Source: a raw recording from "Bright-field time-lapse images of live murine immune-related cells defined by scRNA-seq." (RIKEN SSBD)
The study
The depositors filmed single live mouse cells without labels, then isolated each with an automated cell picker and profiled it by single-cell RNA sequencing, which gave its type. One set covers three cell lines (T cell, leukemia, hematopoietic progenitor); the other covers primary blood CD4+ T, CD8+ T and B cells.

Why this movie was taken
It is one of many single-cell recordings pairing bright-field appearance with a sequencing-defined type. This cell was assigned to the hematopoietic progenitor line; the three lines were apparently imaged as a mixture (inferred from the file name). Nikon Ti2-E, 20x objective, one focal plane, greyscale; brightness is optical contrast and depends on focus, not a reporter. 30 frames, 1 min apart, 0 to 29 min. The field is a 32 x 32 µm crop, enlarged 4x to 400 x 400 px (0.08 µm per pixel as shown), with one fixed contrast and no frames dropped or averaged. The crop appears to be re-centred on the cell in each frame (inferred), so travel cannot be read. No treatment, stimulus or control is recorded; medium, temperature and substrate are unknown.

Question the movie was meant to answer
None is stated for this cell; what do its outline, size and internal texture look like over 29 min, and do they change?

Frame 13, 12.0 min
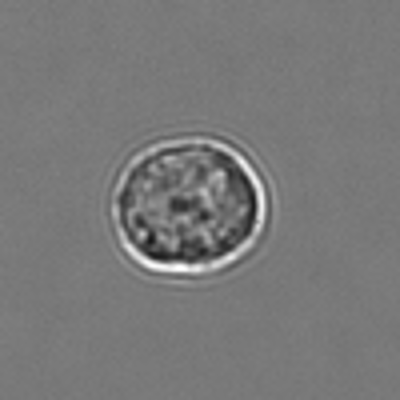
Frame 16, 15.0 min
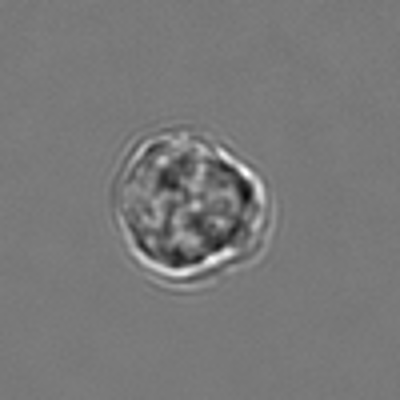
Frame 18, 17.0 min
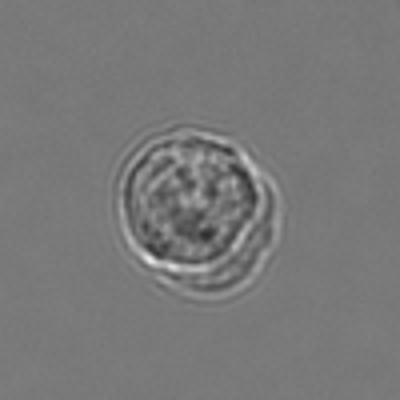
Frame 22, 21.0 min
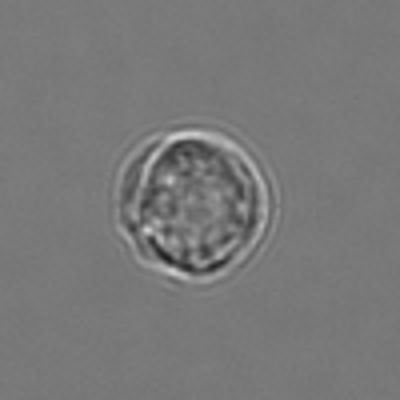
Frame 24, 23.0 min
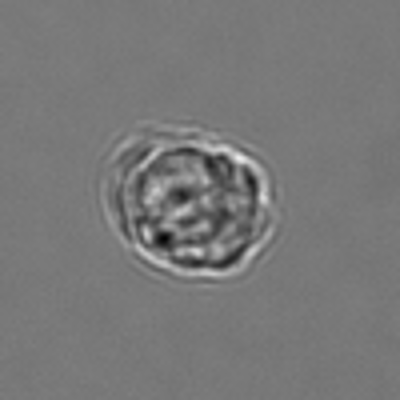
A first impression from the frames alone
The second pale margin appears to open inside the old body outline, not to grow out from it. Seen: at 17 min the body's bright outline is about 11 µm across, and a faint diagonal line lies inside its upper-left edge. At 18 min an outline of about the same size persists, but the granular core has drawn in behind a bright arc, leaving a pale band between arc and edge. At 19 min a disc of roughly this size still surrounds the smaller core, and the first crescent lies beyond it. My notes treated this band as a second protrusion. Inference: organelles may instead have been cleared from an existing cortical zone, or the core shifted within a broader shell. That would be a cytoplasmic rearrangement, not a competing lamellipodium. A tilted fold overlying the body remains a strong rival, and re-centring prevents direct comparison of edge positions.

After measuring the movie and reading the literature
Cell's second pale margin is a stitching ghost
The pale bands that seem to open on both sides of this blood progenitor cell are very probably two pictures of the same drifting cell, taken some seconds apart and blended where two camera tiles were stitched together, so they show no change inside the cell.

Untested first: no uncropped tile, tile time or stitching setting is available, so stitching is inferred, not seen. The averaging of raw data is itself the proposed cause; the 4x enlargement and re-centring could not by themselves create a second outline.

The first reader saw correctly that, at 17 to 19 min, the upper-left pale band lies inside an outline as wide as the earlier body: 10.7, 10.8 and 10.8 µm. The biological reading, that granules withdrew from an existing cortical zone, is not supported.

A second outline of nearly equal size is present, 10.6, 10.5 and 10.9 µm in the same frames. The 'granular core' is the lens where two discs overlap, and each 'sheet' is the part of one disc not covered by the other. Over about ten minutes the upper-left disc fades while the lower-right disc brightens.

The decisive evidence lies outside the cell. Background noise falls to 0.72 of normal when both discs are strong; averaging two exposures predicts 0.71. The faint fixed background also lets frames be registered. In those coordinates a linear two-tile blend explains 96% of the variation in binned noise along y in frames 1-27, and beats a model in which noise depends on frame alone. Noise falls with y within 9 of 9 crops in frames 11-19 and rises in 6 of 6 in frames 21-26. No cell process or whole-frame averaging does that.

The cell moves down and right at about 8-12 µm per minute at frames 17-22, and the discs are offset that way. An offset near 3 µm would mean exposures some 15-20 s apart (inference). Blending two ordinary frames of this cell reproduces the picture.

Double discs occur in plate5_93, frames 1-3, again with noise at 0.70 of normal and a gradient along y. Every frame of the four other movies was viewed: none shows a double disc or a comparable noise trough. The count is 2 of 2 against 0 of 4.

Some measurements do not fit neatly. Frames 27-30 show a second noise change along x without an evident ghost. Rim brightness gives disc 2 about 0.45 in frame 18, where the noise fit gives 0.30. Disc 2 is 9.8 µm in frame 21, offset does not follow speed closely, and contrast also dips in some ordinary frames.

The nearest opened paper, PMC8623113, already names ghosting of moving objects in stitched images. This is a known artefact; what is left is a warning to screen these crops for reduced background noise before using shape or texture.

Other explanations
1. Organelles cleared from a cortical zone, or core shifted in a broader shell (first reader): fits the constant 10.8 µm outline; does not predict an equal second outline, shared rim brightness or the noise trough in empty background. About 1%.
2. Two opposed lamellipodia or spreading: same failures. Under 1%.
3. Tilted fold, bleb or tumbling cell with two rims: could give two discs and a lead-to-trail swap, not the noise. About 1%.
4. Focus change: could lower contrast, not the fine noise gradient along y or two equal outlines. Under 1%.
5. Whole-frame double exposure or frame averaging: noise would be uniform within a crop; gradients at z up to 11 in 9 of 9 frames 11-19 and 6 of 6 frames 21-26 are against it. Under 1%.

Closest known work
Nearest opened: PMC8623113. It says stitched images without simultaneous acquisition may show motion blur and ghosting from moving objects, and describes ghosts as extra edges or replicated regions. Same artefact; differs in being panoramic photography, with no cells and no noise test.
PMC5504007 (MIST; opened, passages only): linear or non-linear blending is applied in tile overlaps, citing work on mosaics of scenes with moving objects. Same mechanism; the passages read do not describe ghosts of live cells.
PMC11512480 (not opened, abstract only): ghosting in the fusion area from misalignment in electron microscopy.
PMC4732040 (not opened, abstract only): seam selection to avoid ghosts from moving foregrounds.
Left as new: only the detection of it in two movies of this dataset.

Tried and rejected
- Tested whether the upper-left edge advances while the core stays still. Background registration works in the main movie (peak 0.54-0.78, runner-up 0.30-0.43; lag-2 shifts agree with summed lag-1 shifts for 17>19, 18>20, 19>21), but the cell travels about 8-12 µm/min at frames 17-22, so this test is uninformative. Registration was poor for 4 steps in other2 and 2 in other4.
- Rolling cell carrying a fold from leading to trailing side: dropped after the noise result.
- Shared drift of neighbour cells: truncated and inconclusive, so why the cells drift is untested.
- Autocorrelation is weak alone: ordinary frame 9 reaches 0.21 against 0.14-0.29 in frames 18-25.
- Isolated gradients with |z| 4-5 occur in 4 frames of other3 and 2 later frames of other4 without a ghost; they lack the noise drop.

